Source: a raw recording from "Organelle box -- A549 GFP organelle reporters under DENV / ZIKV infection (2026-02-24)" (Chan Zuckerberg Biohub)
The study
Live human lung adenocarcinoma A549 cells, each well carrying one GFP-tagged organelle marker, were imaged in 3D on a spinning-disk confocal in two uninfected wells, a Dengue-virus well and a Zika-virus well.

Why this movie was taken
It is one of many fields collected to record organelle markers and label-free cell appearance over time with and without virus; nobody chose it for what it shows. This field is from Zika well D3, one of nine fields there with this marker; fields may overlap and are not independent replicates. Left panel: GFP-tagged VPS35 (retromer / endosomes), the archive's maximum projection, which may not span the full cell depth; gamma 0.7, brightest parts can saturate. Right panel: label-free phase of the same field, one plane. Four frames, at 0, 6, 12 and 18 h after the first frame; filming began a few hours after virus was added (exact delay and dose not given). 0.352 µm per pixel. No channel reports which cells are infected. Cells can move, divide or detach unseen between frames. Bleaching, drift and focus are uncorrected; contrast is fixed across the listed movies.

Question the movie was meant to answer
Do the VPS35 signal and the cells' appearance in phase change over 18 h in a Zika-exposed well, and how do they compare with uninfected wells?

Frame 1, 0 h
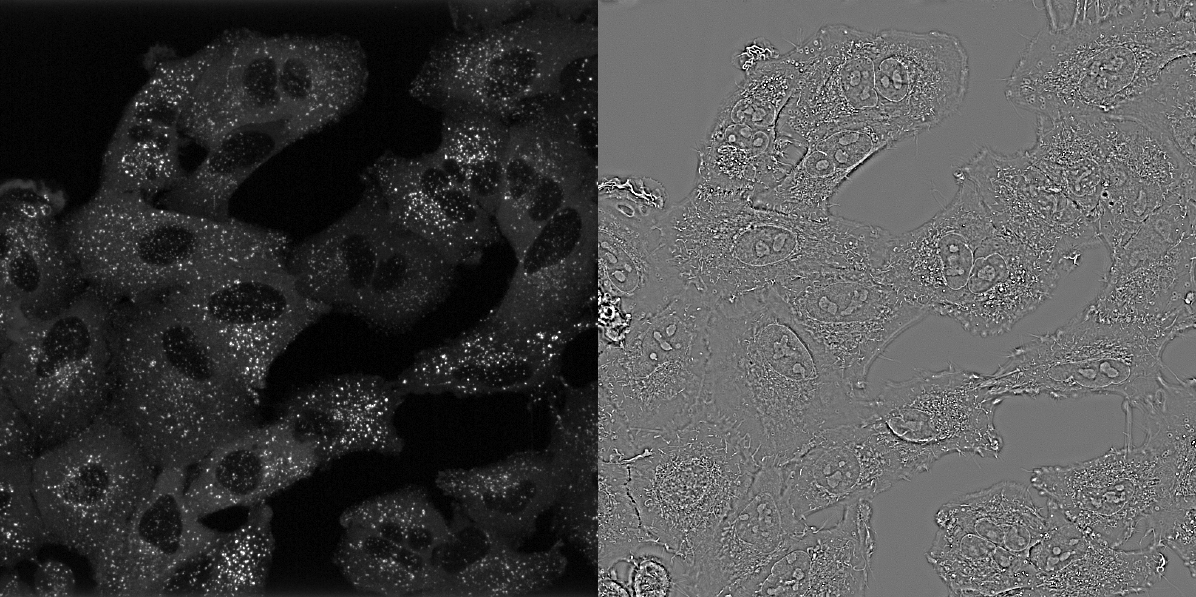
These A549 cells keep VPS35, the scaffold of the retromer cargo-recognition complex, in two exchanging pools: a diffuse cytosolic one and one assembled on endosomes. On endosomal membranes, retromer and its partners sort receptors away from lysosomal degradation, back to the Golgi or the plasma membrane. Both pools are evident here, as a haze that largely spares the nuclei and discrete puncta, roughly a hundred resolved per cell. The dots lying over nuclei are probably endosomes above or below them, stacked by the projection.

Endosome arrangement varies: some cells scatter small puncta throughout the cytoplasm, while others gather brighter ones beside the nucleus, as dynein-driven transport toward the microtubule-organizing centre would do. Overall signal also differs, probably reflecting tagged-protein expression.

Zika is known to enter by endocytosis, fuse from acidified endosomes and replicate on remodelled ER, so infection could disturb this traffic directly or through general stress. Most cells look healthy in phase, spread in connected islands with clear nucleoli and thin margins. Two touching rounded cells at the field edge, one clearly punctate and on fine retraction fibres, could be a pair finishing division; a few compact, ruffled bodies on free edges may be dying cells or debris. With virus added hours ago, this is an early reference rather than a pre-infection baseline, and nothing here identifies infected cells.

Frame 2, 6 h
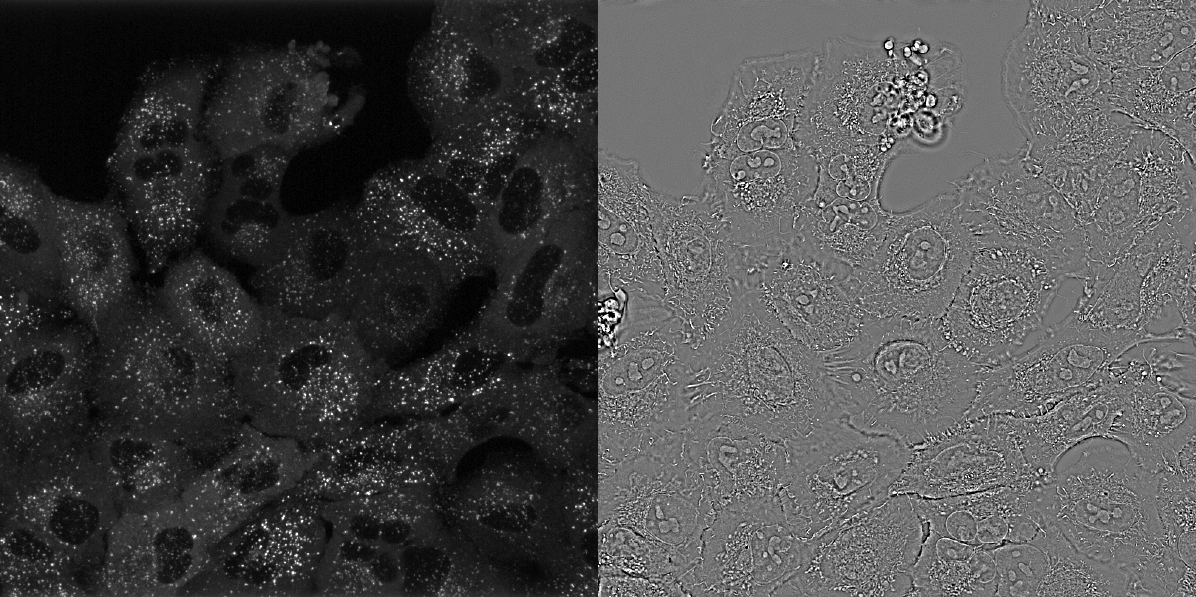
The A549 cells have spread and migrated into open space, closing most of the gaps between islands; cell-free area falls from about 27% to 16% of the field. Division may also have contributed, as the rounded pair seen at the field edge at 0 h has been replaced by spread interphase cells. VPS35 remains split between cytosolic haze and discrete endosomes, with puncta per cell area unchanged, so retromer recruitment looks broadly intact, though static puncta say nothing about cargo sorting.

In one central cell, endosomes crowd into the hollow of a kidney-shaped nucleus, probably around the microtubule-organizing centre. In A549 cells, Zika replication vesicles are known to gather on one side of the nucleus at that centre (PMC13288479), but uninfected cells can look like this too, and similar clusters existed at 0 h.

At the upper island's free edge one cell has probably died. Where two nuclei lay side by side at 0 h, only one is now discernible; beside it sits a cluster of rounded, high-contrast blebs, some carrying diffuse VPS35, and the margin beyond has lost most of its haze. This fits apoptotic fragmentation of one of two neighbours, although the blebs could hide a nucleus. One such event cannot be assigned to Zika.

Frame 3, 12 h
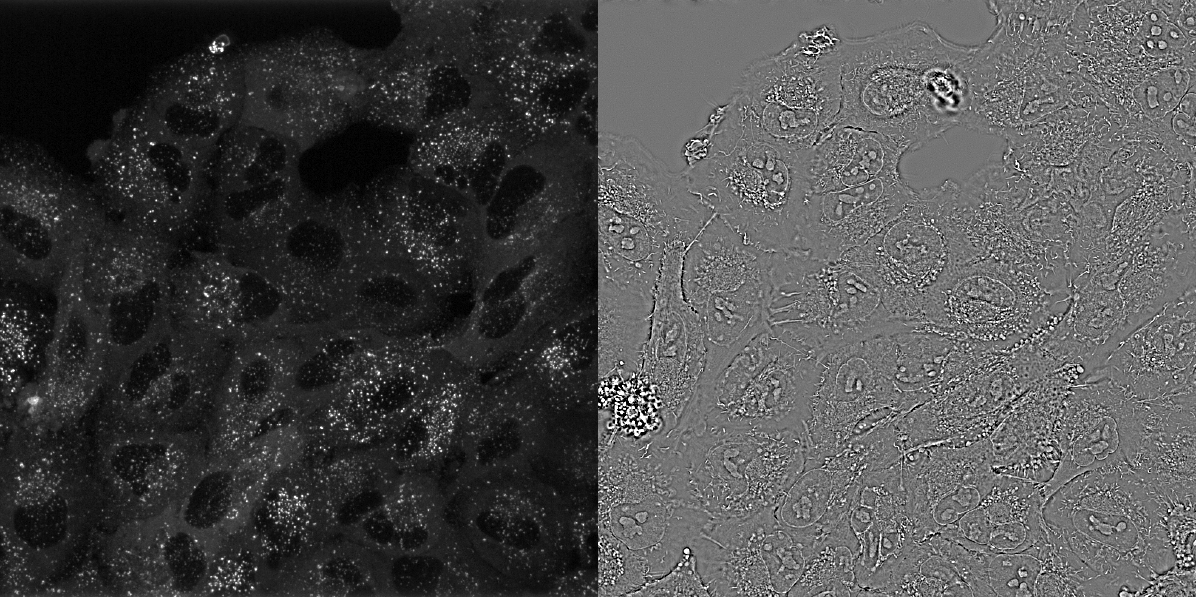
The A549 sheet keeps sealing itself: cells bordering the upper bay have extended and met across its mouth, leaving an enclosed hole, while the slit between central cells has shrunk to a small remnant. Lamellipodial spreading and migration probably drive this, with no mitosis caught.

VPS35 still sits on abundant endosomes over cytosolic haze. A few cells hold tight clusters beside the nucleus, while neighbours keep scattered dots, so this remains cell-to-cell variation rather than a field-wide shift. Some central puncta look finer and dimmer, but across the field typical puncta brightness is only about 6% lower than at 6 h, which bleaching or focus could explain.

The blebs at the upper edge have given way to one compact body beside a well-spread cell with a single intact nucleus and VPS35 puncta, favouring remains of a dead cell on a living neighbour. Other fragment clusters now sit along that edge, one carrying bright VPS35 signal. At the left margin a larger granular clump with a bright VPS35 patch lies about 30 µm from where the earlier clump sat, so it may have moved in or be newly dying. Cell death probably continues at low level; crowding, stress or Zika could each contribute.

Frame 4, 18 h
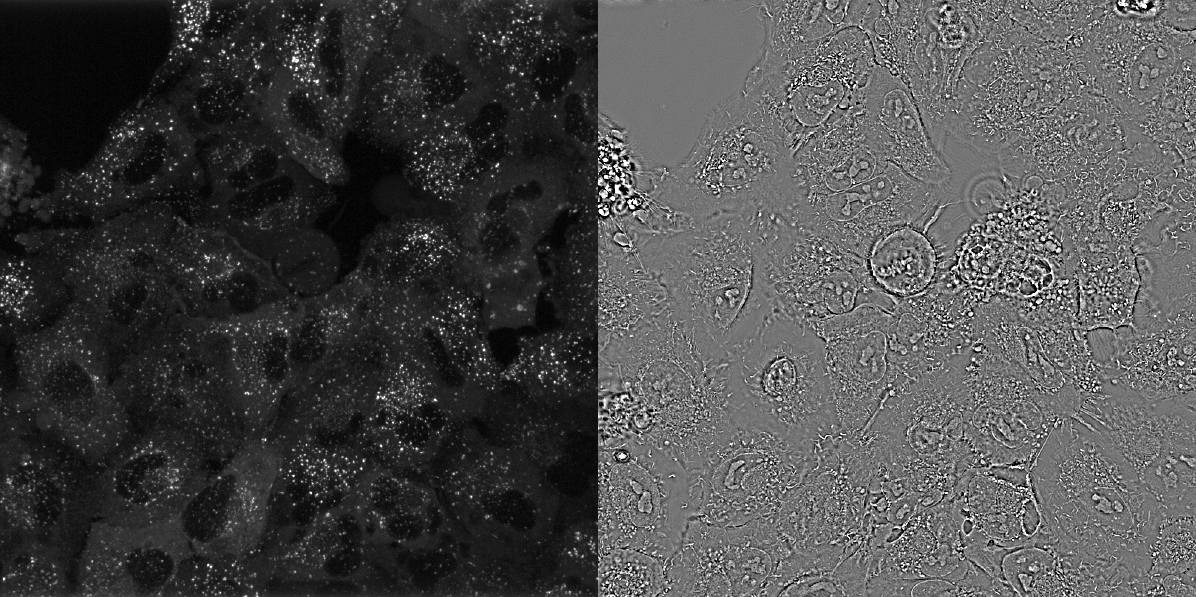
One A549 cell is now in mitosis, probably metaphase, so division adds cells to a sheet still spreading over the upper free space. Beside the central gap it has rounded up on retraction fibres, and a band about 3 µm wide, where VPS35 haze drops by nearly half, coincides with a row of coarse, chromosome-like texture in phase: a plate excluding the cytosolic pool. Only about ten puncta are visible in it. Its haze is as faint as that of the sparsely punctate cell at this place at 12 h, so low expression may explain much of this, though loss of retromer from endosomes is possible.

Its neighbour looks raised and full of vesicle-like bodies, with a pale bleb nearby. Zika can cause cytoplasmic vacuolation and death in other cell types (PMC7508361), but one stressed or dying cell cannot be attributed to it. A blebbed clump with diffuse VPS35 now lies at the left free edge; it may have moved there.

Sealing is incomplete: the enclosed hole persists, reshaped, and a gap lies beside a straight-edged cell that has probably retracted, leaving fibres behind; it may be new or an old slit reopened. Elsewhere VPS35 still marks abundant endosomes, scattered or juxtanuclear, so no field-wide retromer change is evident over 18 h.

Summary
VPS35 is the scaffold of retromer, which cycles between cytosol and endosomes and, in known biology, rescues cargo receptors from lysosomal degradation. From 0 to 18 h these A549 cells kept both pools: a haze largely excluded from nuclei, and abundant puncta, scattered in some cells and gathered beside the nucleus in others.

The larger change was in the cell layer. Cell-free area fell from about 27% at 0 h to 16%, 11% and 10%. By 12 h cells had met across the upper bay, enclosing a hole. At 18 h the hole persisted, reshaped, and another gap was open, either new or a reopened slit. Spreading and migration probably did most of this, with division contributing: one metaphase-like cell at 18 h, and possibly a rounded pair at 0 h.

Blebbed bodies suggest low-level death: a few at 0 h, a cluster on the upper edge at 6 h where one of two nuclei was no longer seen, more by 12 h. At 18 h one cell looked raised and vesicle-filled.

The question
Partly answered. VPS35 stayed on discrete endosomes over haze: resolved puncta went from 62 to 57 per 1,000 µm² of cell area. Four fields from two uninfected wells changed by about −15% to +4%, so this −8% is within their range; a second Zika field fell 22%, and bleaching, focus and the projection intervene. Sheet closure is not specific to Zika either: all four uninfected fields closed substantially. In phase, high-contrast regions (blebs, vesicle-rich cytoplasm and cell edges) rose from about 3% to 9% of cell area here and 4% to 9% in the second Zika field, against 0.6 to 3.5% in uninfected fields at 18 h. The difference vanished when contrast was scaled to each frame's typical texture, and some uninfected frames look softer, so focus may cause it. It is a lead, not a Zika effect: one virus well, infected cells unmarked, and blebbed cells occur without virus.

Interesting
1. The metaphase-like cell at 18 h shows about 10 VPS35 puncta and a dark band through its haze. A metaphase-like cell in an uninfected field had the same band but about 44 puncta and a brighter haze, so loss of retromer from endosomes is not general at this stage; low expression in this cell is likelier. Mitosis is fairly sure, the cause of sparse puncta less so. Minutes-scale imaging with DNA and second endosome markers, through the full cell depth, would test it.

2. Its vesicle-filled neighbour carries clustered VPS35 puncta over the same region, and its pale bleb holds faint haze. The vesicles could be swollen endosomes, other vacuoles or early death. Vesicle-studded cells also appear in uninfected fields, though flatter, so the look is not proof of infection; wild-type A549 cultures have kept their confluency through six days of low-dose Zika (PMC7349056). Viral envelope or double-stranded RNA staining, LAMP1 and a death dye would help.

3. A close pair of nuclei in the upper island at 0 h looked like one binucleate cell, but at 6 h one nucleus was discernible beside fresh blebs, and at 12 h a single-nucleus cell beside a compact body. That favours two apposed cells, one of which died, though a hidden nucleus or cell exchange between frames is possible. Membrane and DNA labels with lineage tracking would decide.

